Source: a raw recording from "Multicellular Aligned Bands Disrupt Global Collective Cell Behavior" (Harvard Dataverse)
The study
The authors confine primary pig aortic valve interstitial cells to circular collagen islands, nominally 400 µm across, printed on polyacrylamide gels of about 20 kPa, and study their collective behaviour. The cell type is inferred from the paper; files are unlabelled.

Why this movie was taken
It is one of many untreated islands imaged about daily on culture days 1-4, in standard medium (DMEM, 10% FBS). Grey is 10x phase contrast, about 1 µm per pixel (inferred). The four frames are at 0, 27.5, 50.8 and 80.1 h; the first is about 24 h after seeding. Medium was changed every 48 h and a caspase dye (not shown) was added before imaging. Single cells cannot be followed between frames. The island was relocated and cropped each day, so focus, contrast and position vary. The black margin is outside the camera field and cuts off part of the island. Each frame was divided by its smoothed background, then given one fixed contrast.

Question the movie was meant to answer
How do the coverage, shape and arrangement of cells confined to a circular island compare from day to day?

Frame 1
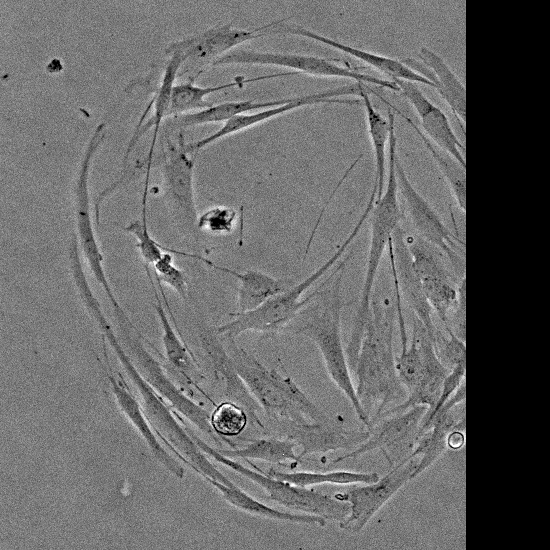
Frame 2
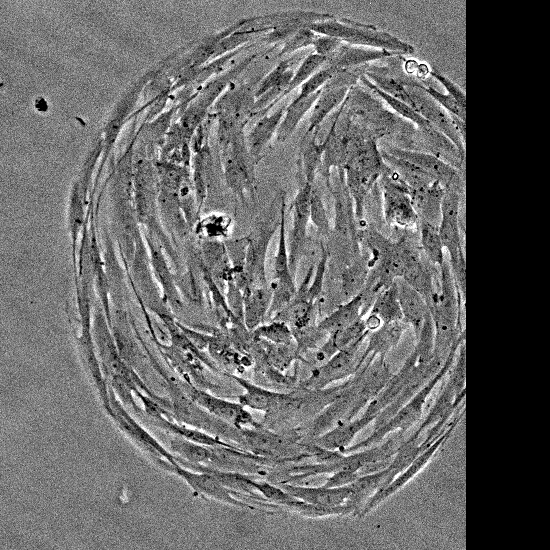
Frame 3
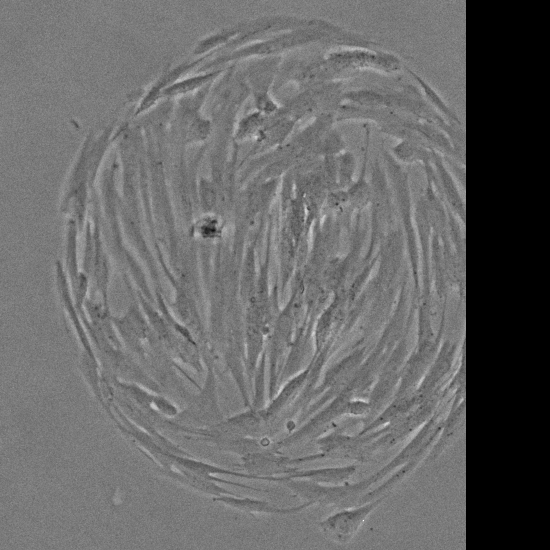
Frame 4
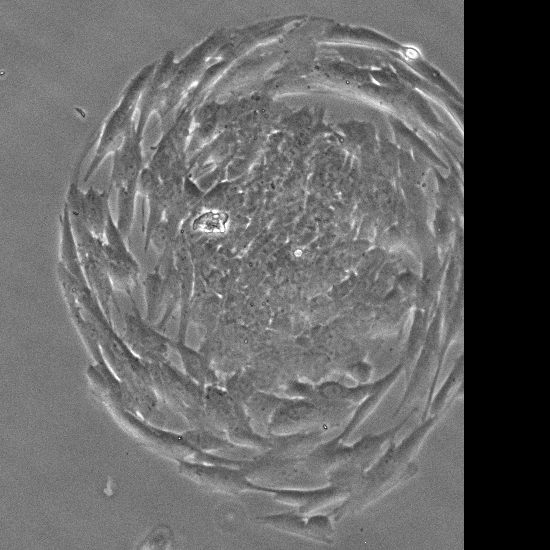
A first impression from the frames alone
Long parallel core gives way to a mottled compact core while the rim stays aligned. Frames: at 53 h (about 51 h by the background) long spindles run in parallel through the middle; by 80 h the core has short irregular boundaries and fine mottling, but surrounding cells still follow the rim. Order therefore rises and then falls in the interior alone. Inference: crowding into overlapping layers, a contractile shift to compact shape, or early aggregation (valve interstitial cells are known to form contractile nodules in culture) could each do this. No mineral-like deposit or cell height is shown. Focus differs, but the earlier notes record strong core direction in three other untreated islands at this time.

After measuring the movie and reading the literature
Aligned core of one cell island turns mottled
In one of four circular islands of heart-valve cells, the long parallel cells seen across the middle on day 3 were no longer visible on day 4, replaced by a mottled patch while the outer ring still followed the edge; whether the cells really lost their order or were hidden under others cannot be told from these pictures.

The deciding tests could not be run: there is no height, nuclear, actin or caspase image, so the cause is untested. One simulation also goes against a strong reading. Laying isotropic grain over the day-3 core at 1.5-2 times its amplitude reproduces the day-4 scores, so parallel cells hidden beneath a granular layer would look the same.

What is seen is clear. By 27 h this island of presumed valve interstitial cells has filled its central gap. At 51 h long spindles run side by side through the middle, inside a ring that follows the edge. At 80 h the ring remains, but the middle is mottled, with short bright seams and no visible long spindles. Core coherence goes 0.43, 0.61, 0.22 and direction order 0.68, 0.89, 0.48, while rim alignment stays at 0.85, 0.83, 0.85. Tile intervals for days 3 and 4 do not overlap; those for direction on days 2 and 4 do, so direction may only return towards its earlier level.

The frames were divided by a smoothed background, cropped daily and refocused, and debris inverts in tone on day 4 in 4 of 4 islands. Blur, noise, contrast inversion and a changed isotropic spectrum do not produce the loss. A focal plane higher in a thicker core could. Against that, the weak day-4 axis differs from the day-3 axis.

Across islands, fine-scale core coherence falls in 4 of 4. Direction loss is strong in 1 of 4, partial and dependent on scale and region in 2, and absent in 1. The steady rim is not general either: in island 14-2 rim alignment falls to 0.30.

I favour crowding after confluence, with shorter or piled-up core cells, at about even odds; a hidden ordered layer is the main rival, and the two may be the same event. The nearest paper opened reports dense low-profile nodules of porcine valve cells in ordinary medium from as early as day 4, and stacking of dense elongated cells is known. What may be left as new is the sequence of an aligned then mottled core inside an aligned ring, in one island. I did not find it in a limited search. The source paper's title names aligned bands, but its text could not be opened. A day-4 confocal stack with nuclei and actin would settle whether the band is lost or covered.

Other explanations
1. Focus on an upper granular layer or ruffled surface hiding spindles that remain parallel: about 0.3. For: debris tone inverts on day 4 in 4 of 4 islands; coherence falls in 4 of 4; grain at 1.5-2 times amplitude over frame 3 gives the frame-4 values. Against: the residual axis in frame 4 (about 125-145 deg) is not the day-3 axis (about 100 deg); blurring frame 4 shows no hidden axis; day-4 optics left direction intact in 1 of 3 others. Pure blur, contrast inversion or a changed isotropic transfer are rejected. This overlaps with the favoured account if the upper layer is itself the product of crowding.

2. Contractile shape change / early aggregation: about 0.12. For: clearer gap between core and rim at upper right. Against: no raised mass seen; no height channel. Island radius cannot be used, since two circles were set by eye.

3. Cell death or rounding: about 0.05. Few round bright bodies; caspase images unavailable.

4. Crisscross bilayer as sole cause: about 0.03. Weak turned axis, but no two-peaked 90 deg spectrum.

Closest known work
Nearest opened: PMC3482191. Same: porcine aortic VICs, control medium, dense 50-200 um nodules distinct from the monolayer, low in profile, as early as day 4. Differs: unpatterned, shown at 21 days, orientation not measured. Left as new: at most the order in which a confined core looks aligned and then mottled inside a ring that stays aligned, in 1 of 4 islands.

PMC10019763 (opened): myoblast sheets stack into perpendicular layers at stationary defects, and dividing cells in dense defect-free regions cannot intercalate. Differs: myoblasts, orientation kept in each layer.

PMC7675981 (opened): dense sheets form myosin-driven nodules. Differs: mesothelioma lines, about a week or more.

PMC10778193 (opened): VIC spheroids, core apoptosis. Differs: 3D.

PMC10334361 (not openable): source paper.

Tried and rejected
Rejected as causes: blur, noise and centre shift; contrast inversion and isotropic spectrum change. Not rejected: an overlying granular texture. Not found: hidden long spindles at coarser scale, clear 90-degree crisscross. Withdrawn from my first draft: that two other islands keep direction fully, that the loss of direction is confined to this island, that a size or crowding threshold is involved, and that constant radius argues against contraction. Circle fits were about 7-8% too large for the other islands (radii scaled by 0.93) and two main-island circles were set by eye; a check uses same-size squares instead.

